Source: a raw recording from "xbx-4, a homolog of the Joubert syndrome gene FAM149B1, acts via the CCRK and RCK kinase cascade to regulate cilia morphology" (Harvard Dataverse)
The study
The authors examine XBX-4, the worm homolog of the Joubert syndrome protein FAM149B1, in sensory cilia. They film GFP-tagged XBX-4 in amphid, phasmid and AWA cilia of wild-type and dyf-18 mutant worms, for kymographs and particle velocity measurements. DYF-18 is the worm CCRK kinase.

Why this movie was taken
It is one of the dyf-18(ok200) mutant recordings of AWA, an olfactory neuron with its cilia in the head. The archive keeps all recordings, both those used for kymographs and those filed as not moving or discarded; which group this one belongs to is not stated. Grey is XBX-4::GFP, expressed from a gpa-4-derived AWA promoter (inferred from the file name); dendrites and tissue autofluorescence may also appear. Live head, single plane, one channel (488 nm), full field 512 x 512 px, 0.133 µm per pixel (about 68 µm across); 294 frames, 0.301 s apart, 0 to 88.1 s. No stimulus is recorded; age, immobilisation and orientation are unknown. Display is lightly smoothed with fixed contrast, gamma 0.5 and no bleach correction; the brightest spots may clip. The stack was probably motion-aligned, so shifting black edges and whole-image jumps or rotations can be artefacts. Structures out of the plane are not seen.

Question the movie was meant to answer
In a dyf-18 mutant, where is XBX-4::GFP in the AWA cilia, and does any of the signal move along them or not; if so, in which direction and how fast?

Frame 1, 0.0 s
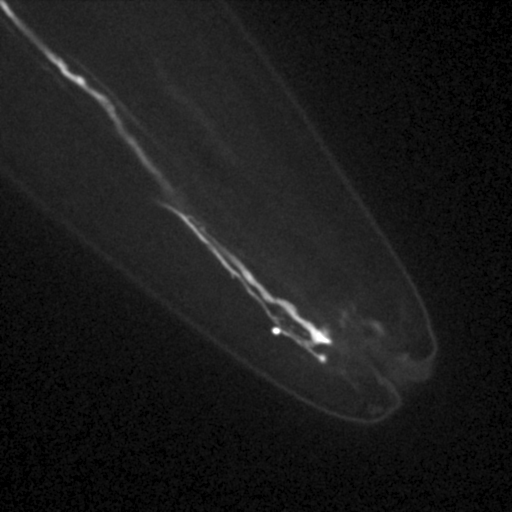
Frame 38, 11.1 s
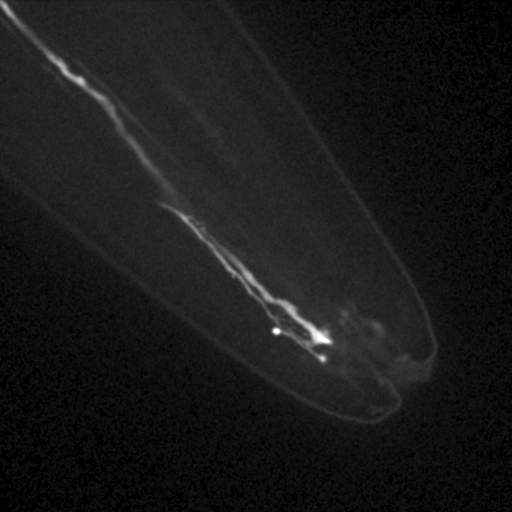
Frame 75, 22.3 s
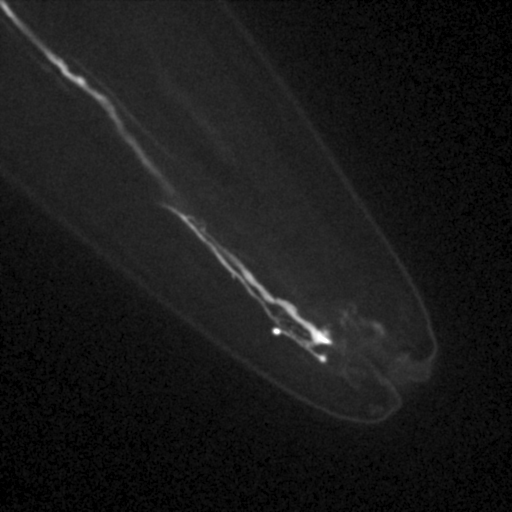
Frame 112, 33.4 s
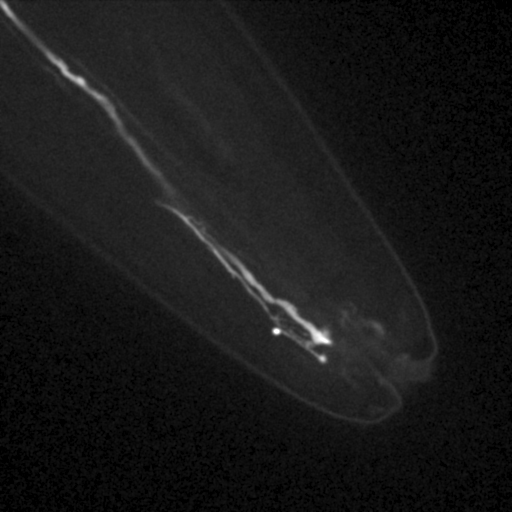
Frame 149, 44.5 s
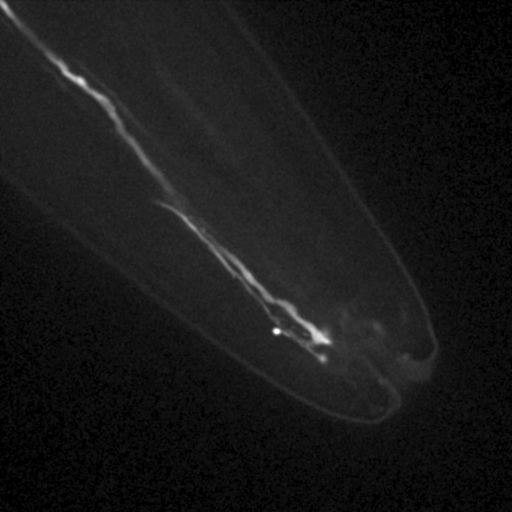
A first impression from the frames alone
The moving pool enters from the side of the thick process, not from the swelling at the presumed dendritic ending. From the movie: trains first appear along a strand about 2 µm long joining the thick process to the long process, while the swelling stays fixed and launches no visible train. Known: IFT normally assembles at the ciliary base, usually at the dendritic ending. Inference: the base may be displaced behind the ending, leaving the swelling as periciliary membrane or an overgrown dendritic tip. Alternatively, the process could begin at the swelling along an out-of-plane route that only comes into view at the strand.

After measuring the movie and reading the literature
Cilium traffic first seen beside dendrite tip
In one mutant worm's smell neuron, protein trains first come into view on a thin strand beside the dendrite, about 6 µm behind its swollen end, and run backwards for roughly 20 µm, but whether the cilium really begins there was not tested.

What would decide the question, a transition-zone or basal-body marker with a z-stack in several animals and wild type, does not exist in these files. What follows concerns one neuron.

A dyf-18 AWA thick process ends in a swelling near the nose. Beside it a thin process runs back along the head, carrying XBX-4::GFP trains away from the nose, with fewer returning. The reader said trains come in by a short strand from the side, not from the swelling. The first half holds: speed in the strand is 1.31 µm/s, against 1.1-1.4 further along, and the strand correlates with the later stream at r 0.53, above the 99% null of 0.37. Peak counts are alike before and after the bend, 19 to 20 in 56.6 s, though not matched singly.

That the strand meets the flank of the thick process is weaker. The entry pixel gives r 0.55 in early frames, without a matched null, 0.31 over frames 1-188 (the 95% null), and nothing at the expected lag later. The multi-position seed is secure only to (281,311).

Could the bright thick process hide trains from the swelling, 6.3 µm forward? Synthetic trains at one fifth amplitude, or one tenth with blur, scored 0.55 and 0.39 against a real 0.20. A comparable stream in or near focus is unlikely. Launch inside the clipped swelling is untestable.

Several measurements go against a base at the strand. Signal falls about six-fold and widens up the strand, as if leaving focus. A low-side arc scored 0.37 against a null of 0.27. In late frames the stub towards the deposit was as strong as the strand, 0.37 against 0.36.

The source is a single focal plane, so an axoneme passing above or below the thick process, or overlap of two endings, could produce an apparent side entry. The correlation maps average over frames, and the entry is not stable between early and late frames. Smoothing and clipping hide detail at the swelling; alignment cannot explain ordered travel with sub-pixel drift.

I prefer a flank-launched backward cilium with periciliary membrane ahead (about 45%), with a hidden start nearer the swelling close behind (38%). Nearest opened work is PMC11593760: ectopic branches at the AWA cilium base after IFT loss. What may be new is only the place and direction of the first visible trains.

Side entry was seen in 0 of 5 other movies; most could not test it. The source paper could not be read. No effect of dyf-18 is claimed.

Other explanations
(1) Base at or nearer the swelling, route out of plane until the strand: about 38%. For: dimming and widening, arc 0.37 against null 0.27. Against: injected 0.1x, sigma 3 px trains score 0.39-0.61 on the tested routes, so real ones must be dimmer, more blurred, or elsewhere. (2) Second AWA ending or other labelled process overlapping in projection: about 12%. For: single plane, flank contact weak in later frames. Against: no second dendrite seen feeding the strand. (3) Feed from the stub or deposit strand: about 4%. For: late stub r 0.37 at -6; signal sd doubles at the bend, 0.0066 to 0.0136, which defocus or a second feeder could give; similar peak counts do not exclude this. Against: no trains in kymographs, deposit r 0.24 at -8. (4) Drift, flicker or alignment artefact as the cause of the trains: about 1%; against: sub-pixel drift and ordered lags.

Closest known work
Nearest opened: PMC11593760 (passages): ectopic branches from the AWA PCMC when IFT is lost, in the same neuron; differs in genotype and in IFT being lost; no side entry or backward cilium in the passages read. PMC6624019 (opened, passages): AWA PCMC branches in tub-1; no entry map. PMC9391949 (opened): states that dyf-18 loss elongates cilia; caption marks AWA base, dendrite and dendritic branches; static marker, dyf-18 alone not in its strain list. PMC11043347 (opened, passages): trains form at the base and cross the transition zone; phasmid cilia, base resolved. PMC13126320, PMC8492061: listing only, not opened. Left as new: only where the first visible trains lie relative to the AWA ending, and their backward course, in one animal.

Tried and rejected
Deposit or end-spot feed: no trains in kymographs, but the stub stays unresolved. Rear thick process: at its null. Sharp-train injection repeated with dim and blurred trains because defocus was the worry. Focus-step frames 194-202 as a z-step: strand dims, no link to the swelling appears; step size unknown, so not a z-stack. Other movies: flicker, motion or defocus. 044 lower process: forward r 0.31-0.37 at 3-4 frames per 1.5 µm over 3.5-8 µm, but reverse r also 0.37 at 5-6.5 µm. Not done: null for the early window, event-by-event matching of peaks; no analysis calls remained.

